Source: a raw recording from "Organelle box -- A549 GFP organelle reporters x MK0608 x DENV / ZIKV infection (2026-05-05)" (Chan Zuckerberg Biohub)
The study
Live A549 human lung adenocarcinoma cells carrying one GFP organelle marker and one mCherry virus reporter are filmed with or without dengue or Zika virus, and with MK0608 (an inhibitor of viral genome replication) or its solvent DMSO.

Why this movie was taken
It is one of 16 fields of the uninfected, DMSO vehicle control, for comparison with uninfected MK-0608 (30 uM) and Zika-infected DMSO wells. Fields may overlap and are not independent replicates. Top left: GFP-TOMM20 (mitochondrial outer membrane), maximum projection that may not span the whole cell depth. Top right: label-free phase, one plane. Bottom left: mCherry pAL17, a ZIKV translocation sensor; from general knowledge, such sensors are anchored in the endoplasmic reticulum and move to the nucleus once cut by viral protease. Bottom right: merge, GFP green, mCherry magenta. Spinning-disk confocal; 0.353 µm per pixel; four frames at 0, 6, 12 and 18 h after the first, so events between frames are unseen. Fluorescence is reduced in size, with gamma 0.7 and fixed contrast; bright parts can saturate. No correction for bleaching, drift or focus. Nobody chose this field for what it shows.

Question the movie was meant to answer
Without virus or drug, do mitochondrial layout, sensor location and brightness, and cell number and shape change over 18 h, and if so how?

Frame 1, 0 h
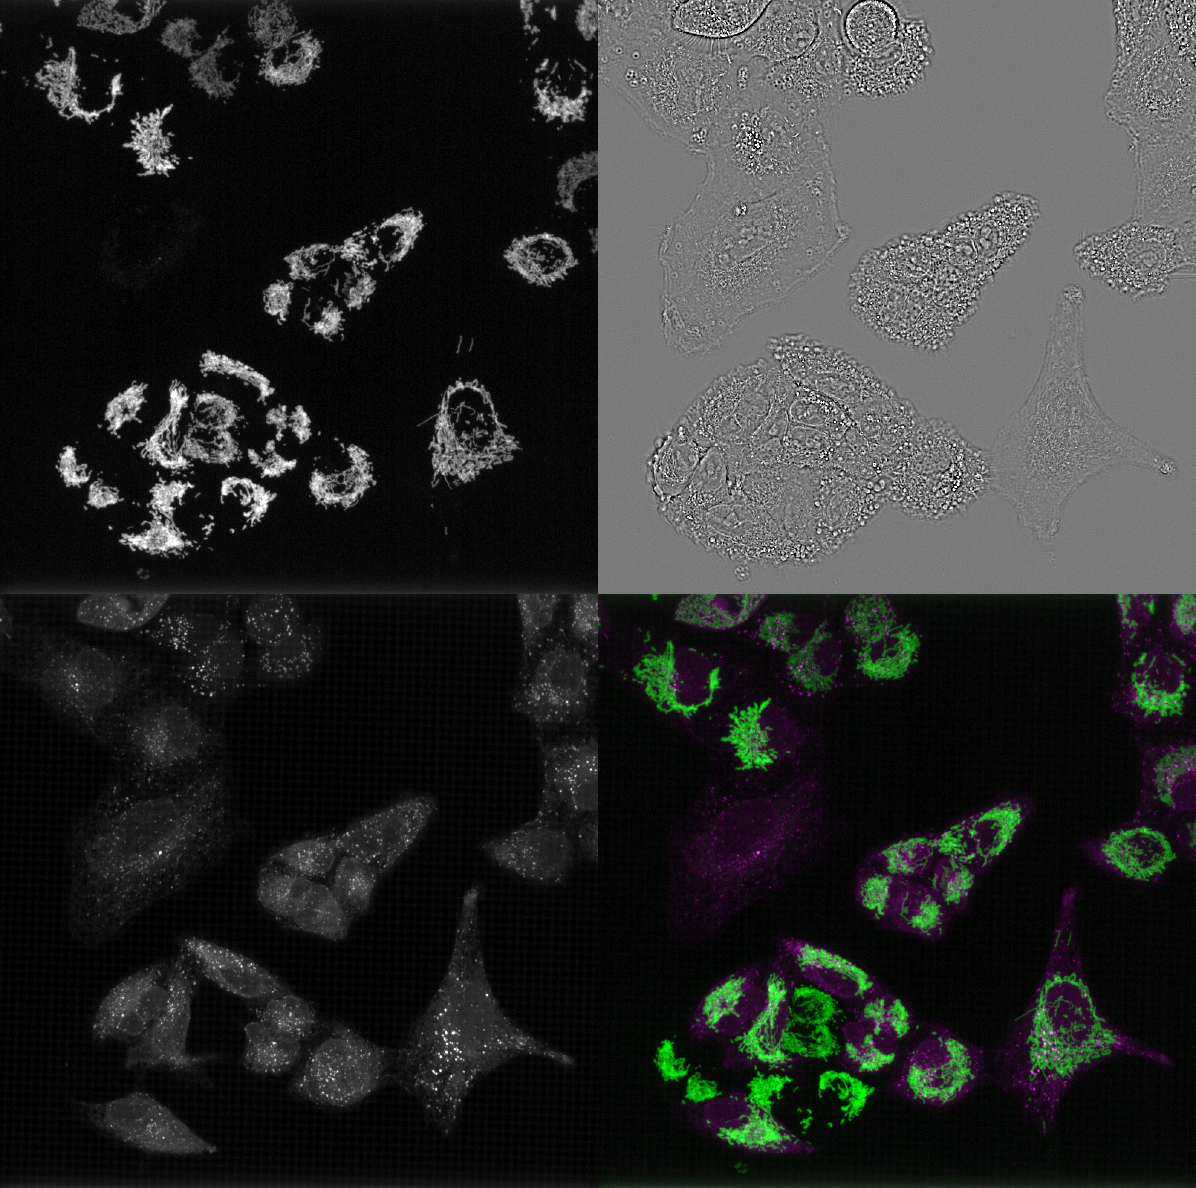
These A549 cells, derived from human lung adenocarcinoma, are growing as subconfluent epithelial islands with free substrate to spread into. GFP-TOMM20, part of the import machinery in the mitochondrial outer membrane, outlines a network normally shaped by fusion, fission and transport along microtubules. The pAL17 sensor should stay tethered to the endoplasmic reticulum until viral protease cuts it and its mCherry fragment enters the nucleus. With no virus and only DMSO, this well asks how much either readout drifts through growth, crowding and movement alone.

At the start, the mitochondria form dense, partly tubular networks around or to one side of the nuclei, and compact clumps in packed islands; TOMM20 reports their layout, not their function. The well-spread, triangular cell resolves into longer tubules, with a few lone mitochondria reaching toward its protrusion. The sensor is diffuse with bright puncta, and no nucleus stands out strongly, though some are about as bright as their cytoplasm, so the baseline is not nuclear exclusion. The puncta may be lysosomal mCherry or aggregates; this frame cannot tell.

Expression is mosaic: a large flat cell carries sensor but almost no GFP-TOMM20, while several cells in the large island show the reverse. Two cells in the upper group are rounded. One, cut by the field edge and held by retraction fibres, is probably in mitosis: a dark bar free of both sensor and mitochondria crosses it, as condensed chromosomes would. The other shows no such bar and could be entering division or detaching.

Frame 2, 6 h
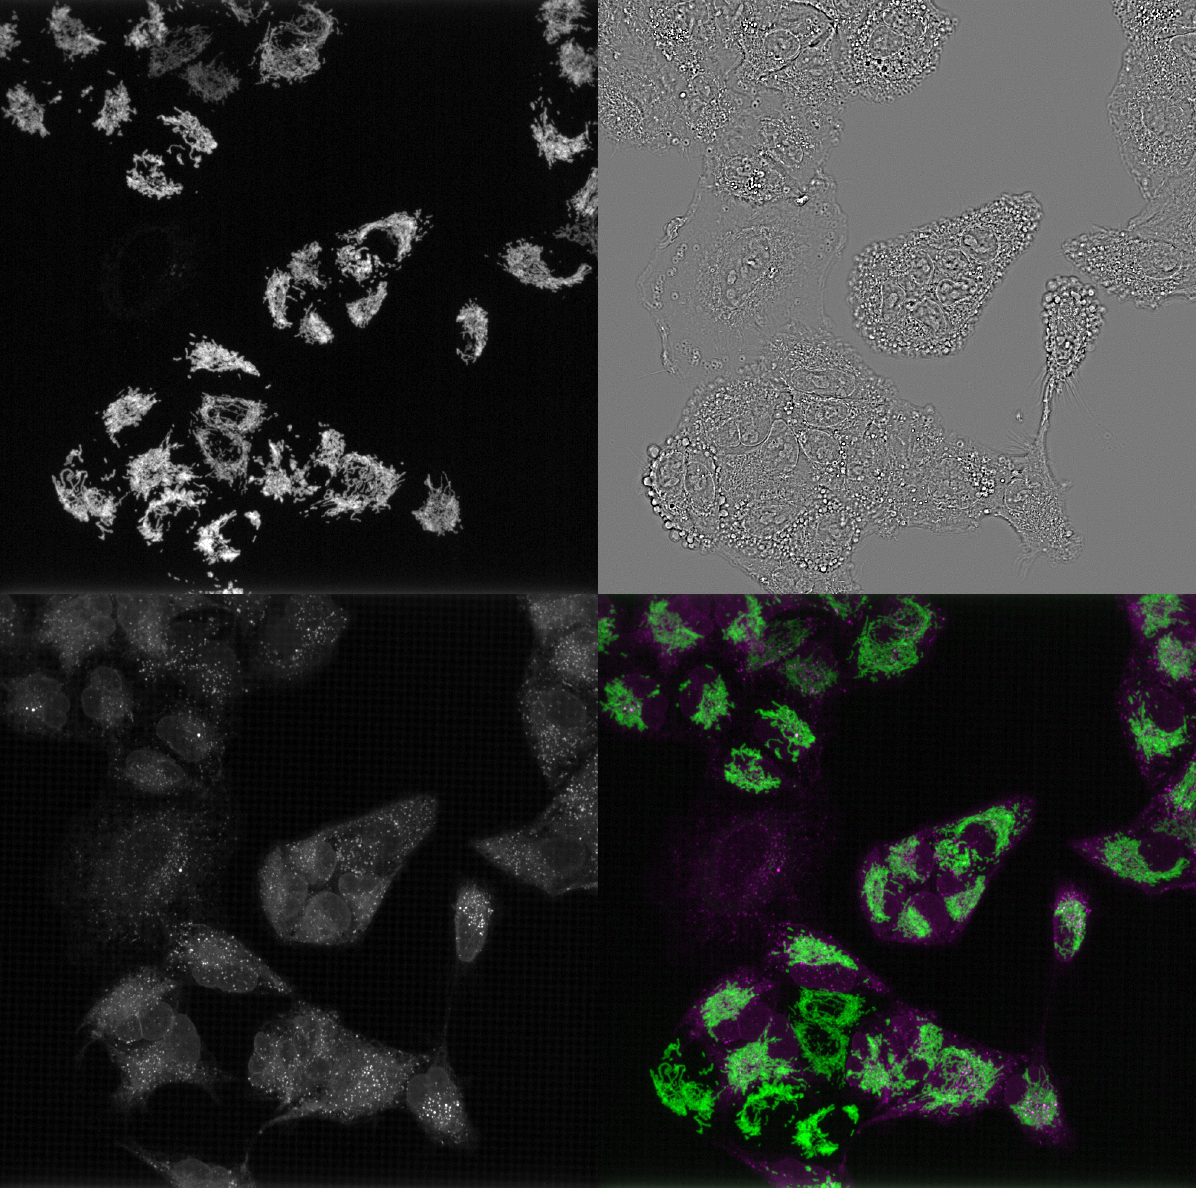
The culture is growing and rearranging while its mitochondria stay tubular. The large triangular cell has probably divided: two smaller cells with its bright sensor puncta now occupy its territory, each with its own mitochondrial network, joined by a long thin strand that also carries sensor. This would fit daughters crawling apart while still tethered, one against the large island and the other rounded up and narrow. Mitosis itself fell between frames, so the pairing is inferred. In the upper group, a single mitochondrial clump has likewise given way to two neighbouring ones, each beside its own nucleus, and two spread cells lie by the edge where the cell with the chromosome-like bar was, perhaps its daughters. The other rounded cell has flattened; two networks lie where it and its neighbour were, so reattachment fits better than division.

The large island has spread and joined its neighbours, while the compact central island keeps its outline. The brightest sensor puncta are already scarcer, about half as dense per cell-covered area as at the start, while the diffuse signal has not fallen; turnover of a long-lived pool, bleaching of it or focus could each do this. Faint nuclear rims, fitting sensor in the nuclear envelope, are visible in several cells. Some nuclei are smooth discs as bright as, or slightly brighter than, their cytoplasm. Without viral protease, this is probably uncleaved background, perhaps free mCherry or cell thickness, and raises the bar for calling translocation.

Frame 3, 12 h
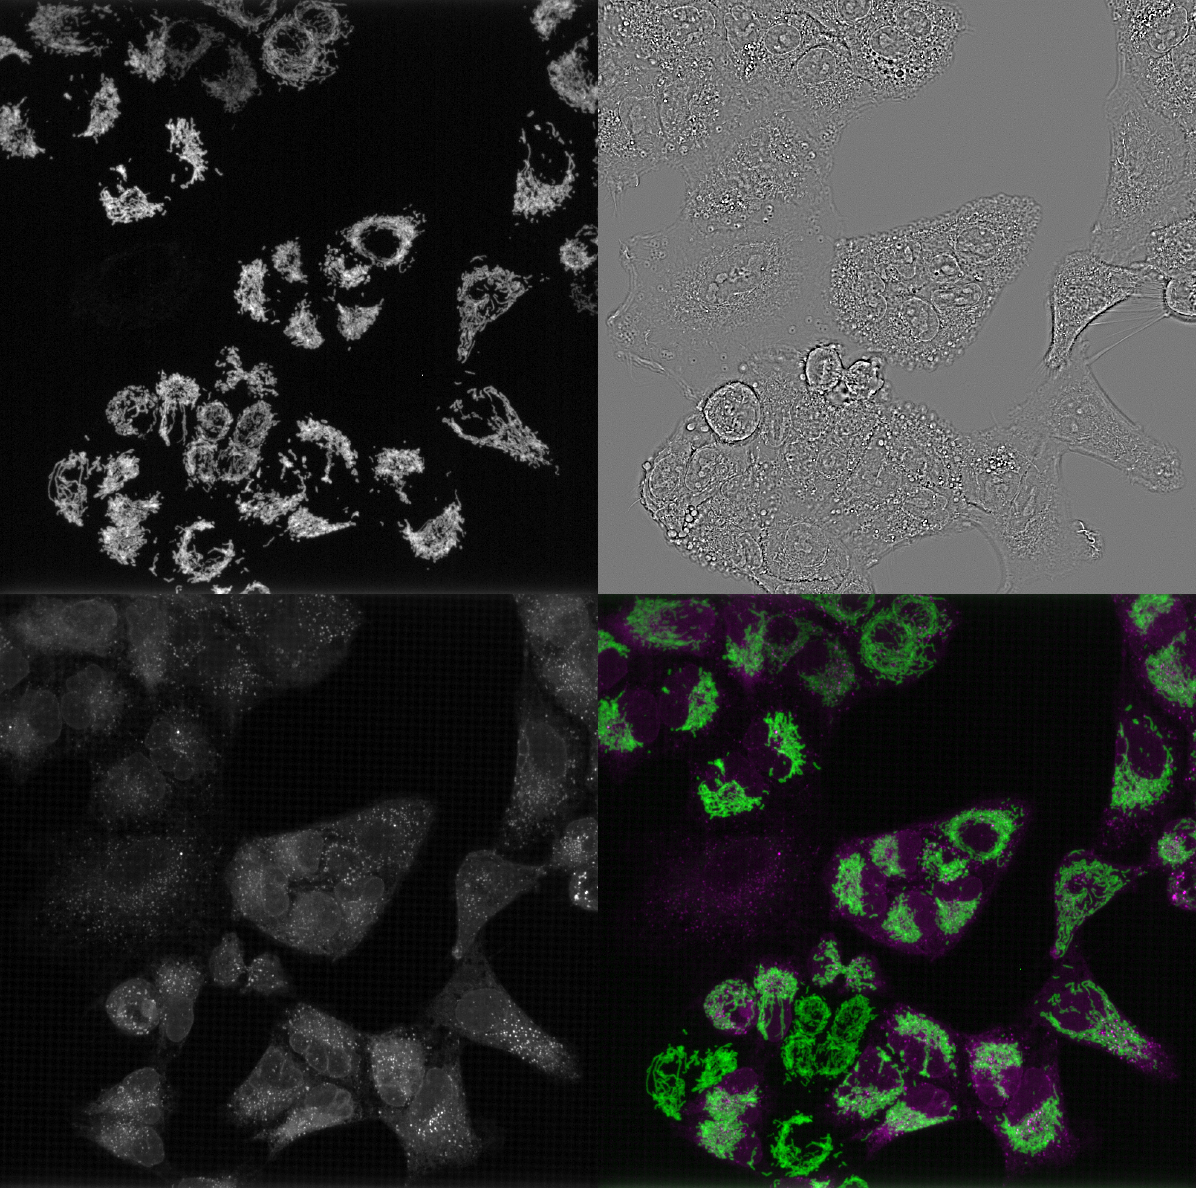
The population is proliferating, and its mitochondria are being shared out between daughters. In the large island, the two sensor-poor cells with neighbouring mitochondrial rings have probably both divided, because four similar networks now sit in their place. At the island's upper edge, two small rounded cells with facing mitochondrial clusters look like daughters just after cytokinesis. A larger, phase-bright round cell nearby is very probably in metaphase: a dark bar excludes sensor and mitochondria as a chromosome plate would, with the mitochondria packed around the periphery. Beside that bar, a mitochondria-free zone carries sensor about one and a half to two times as bright as the outer cytoplasm. In other cells the spindle occupies a zone largely free of membranes [PMC9066052], so some of this sensor may be soluble rather than ER-anchored, though ER gathered at a spindle pole could look similar. Another cell has rounded at the field edge, held by retraction fibres.

The narrow cell and its strand are gone. Two spread cells now meet in that gap, and the flatter one, rich in sensor puncta, is the better match, but either could be the narrow cell. Losing the strand does not decide whether it linked daughters. Flattening lays mitochondria out there as long, separate tubules, so shape alone alters the apparent network. The central island keeps its six mitochondrial clusters as it shifts toward its neighbours.

Bright sensor puncta are now about a third as dense as at the start, although the newly rounded edge cell is packed with the brightest ones and the diffuse signal holds up. Nuclear rims persist, and no nucleus shows strong accumulation.

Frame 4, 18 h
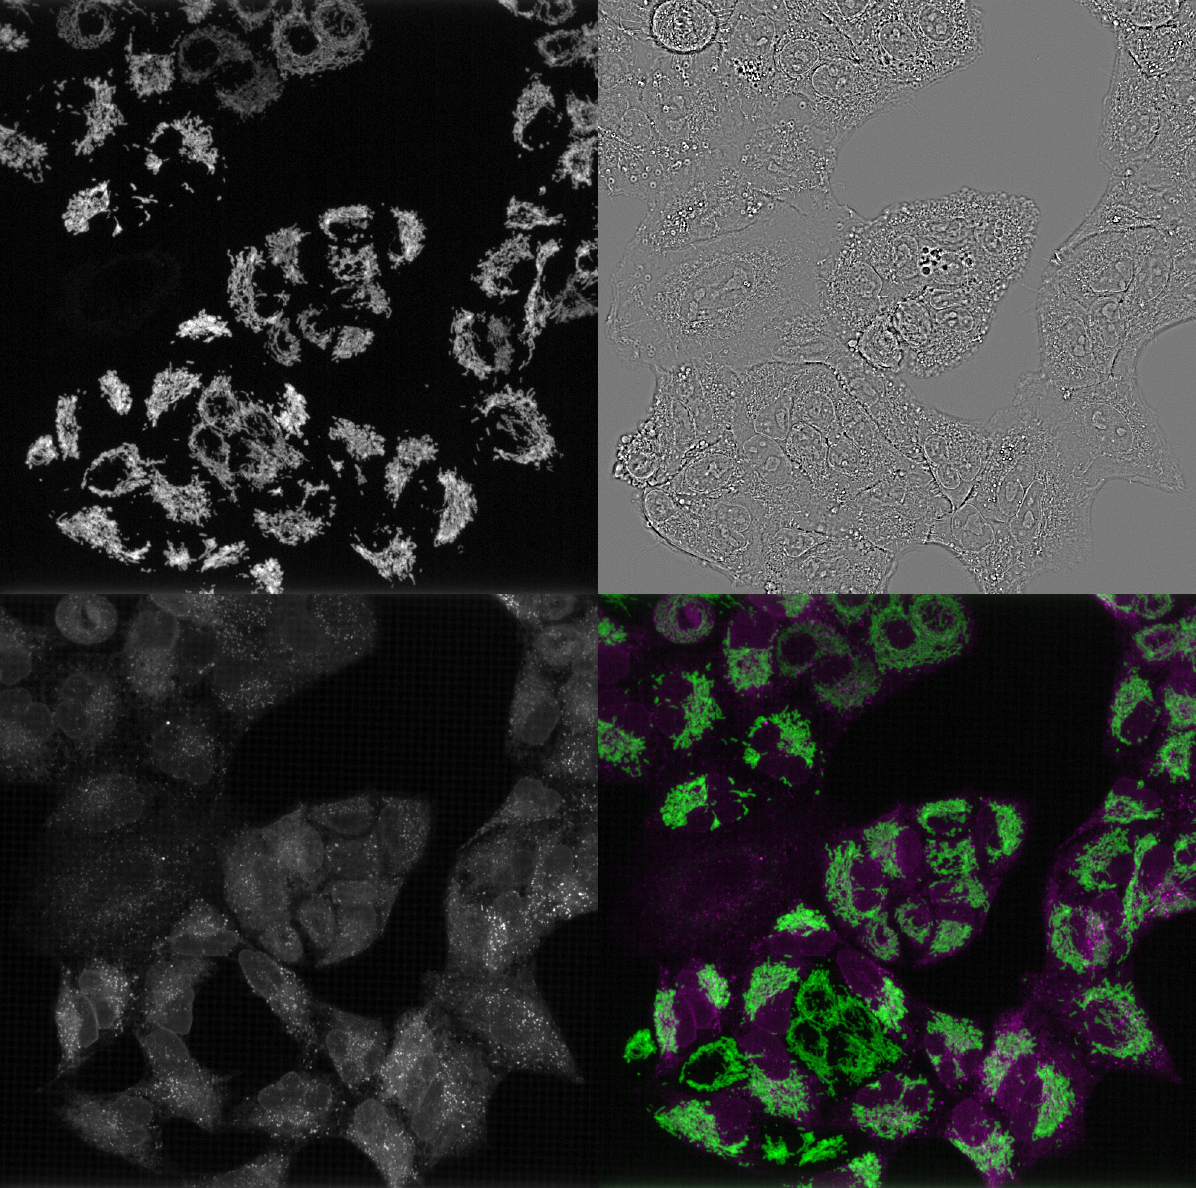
The mitotic cells have mostly completed division and flattened back into an increasingly continuous sheet, which now covers about three-quarters of the field. Two adjacent cells with compact mitochondria and bright sensor puncta now sit near where the large round cell stood, fitting its division. The rounded daughter pair has probably become two elongated cells at the island's edge. In the upper group, a newly rounded cell is very probably in metaphase: a dark bar lacks both sensor and mitochondria, the mitochondria ring the periphery, and the sensor is again brightest beside the bar. At the large island's outer margin, a small sensor-poor cell bulges and blebs with compact mitochondria; retraction, division or injury could explain it.

The central island now has about eight nuclei and mitochondrial clusters, consistent with two divisions: one large mitochondrial ring has given way to two networks, and a pair of neighbouring cells with sharp phase outlines replaces another cell. One island cell has gained refractile globules, about 1 to 2 µm across, perhaps vacuoles or lipid droplets, and its mitochondria form a mesh with round gaps there, some of them holding a globule, as if pushed aside. As the right-hand cells join up, the long tubules of one flat cell give way to a denser perinuclear network.

Sensor-poor cells still lack sensor, fitting inherited expression. Bright puncta stand out in some right-hand cells beside where the edge cell had rounded, so they may have come in with that cell or its daughters; across the field bright puncta remain scarce, so this is not a general recovery. No nucleus strongly accumulates sensor: without virus, division and crowding change mitochondrial layout far more than sensor location.

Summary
A549 cells grow as epithelial islands, spreading, rounding to divide and flattening again, and their mitochondria follow those changes. GFP-TOMM20 reports the outer-membrane network; the pAL17 sensor should stay ER-tethered unless viral protease cuts it. At 0 h, separated islands held dense networks beside or around nuclei, well-spread cells had longer tubules, and one edge cell was probably in mitosis. By 6 h the large triangular cell was gone and two tethered smaller cells occupied its territory, perhaps daughters. The strand's disappearance by 12 h does not settle this, because either of two spread cells nearby could be the narrow one. At 12 h a rounded pair and a probable metaphase cell marked ongoing division, and two sensor-poor cells had become about four. By 18 h those round cells had gone, islands had merged into a more continuous sheet, the central island had about eight nuclei and mitochondrial clusters instead of six, and another probable metaphase cell had rounded in the upper group. Mitochondria remained largely tubular throughout.

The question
Partly answered. Cell number rises, shown best by the large island at 6, 12 and 18 h and the central island at 12 and 18 h, although migration across the field edge prevents an exact count. Cell-covered area grows from about half to about three-quarters of the field. Shapes change reversibly as cells round, elongate and spread. Mitochondria redistribute with shape and division, without obvious general fragmentation. The sensor stays mainly diffuse and punctate, with faint nuclear rims clear from 6 h. Some nuclei match or slightly exceed their cytoplasm, but none strongly accumulates it, whereas many nuclei in a Zika-infected field of the same experiment become far brighter than their cytoplasm by 12 to 18 h. The brightest puncta about halve in density by 6 h, fall to about a third by 12 h and stay low at 18 h, despite bright clusters in some right-hand cells. Diffuse sensor does not fall. A second field of this well and one uninfected MK-0608 field show the same decline, so it is not peculiar to this field; turnover, bleaching and focus remain unseparated. Six-hour gaps prevent firm lineages.

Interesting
1. The large flat cell with almost no GFP-TOMM20 stays single in all four frames while neighbours multiply. It may be senescent or polyploid, or simply slow-cycling; 18 h is too short to decide, so my confidence is low. Longer tracking, EdU, DNA content and senescence-associated β-galactosidase would test this, and TOMM20 antibody would show whether only the reporter is missing.

2. In probable mitotic cells at 0, 12 and 18 h, the sensor is brightest in a mitochondria-free zone beside the chromosome-like bar. Spindles in other cells lie in a largely membrane-free zone [PMC9066052], so part of the signal may be soluble mCherry, which could also explain the modest nuclear baseline; my confidence is moderate to low, because ER gathered at a spindle pole is possible. An ER marker, a DNA dye, photobleaching recovery and a blot for free mCherry would test this.

3. Bright sensor puncta persist without virus and vary greatly between cells, including in the two possible daughters at 6 h. They could be mCherry surviving in lysosomes, where it is known to keep fluorescing [PMC3931630], or ER aggregates; I moderately favour lysosomes. LAMP1 and ER co-labelling, plus lysosomal inhibition, would test this.

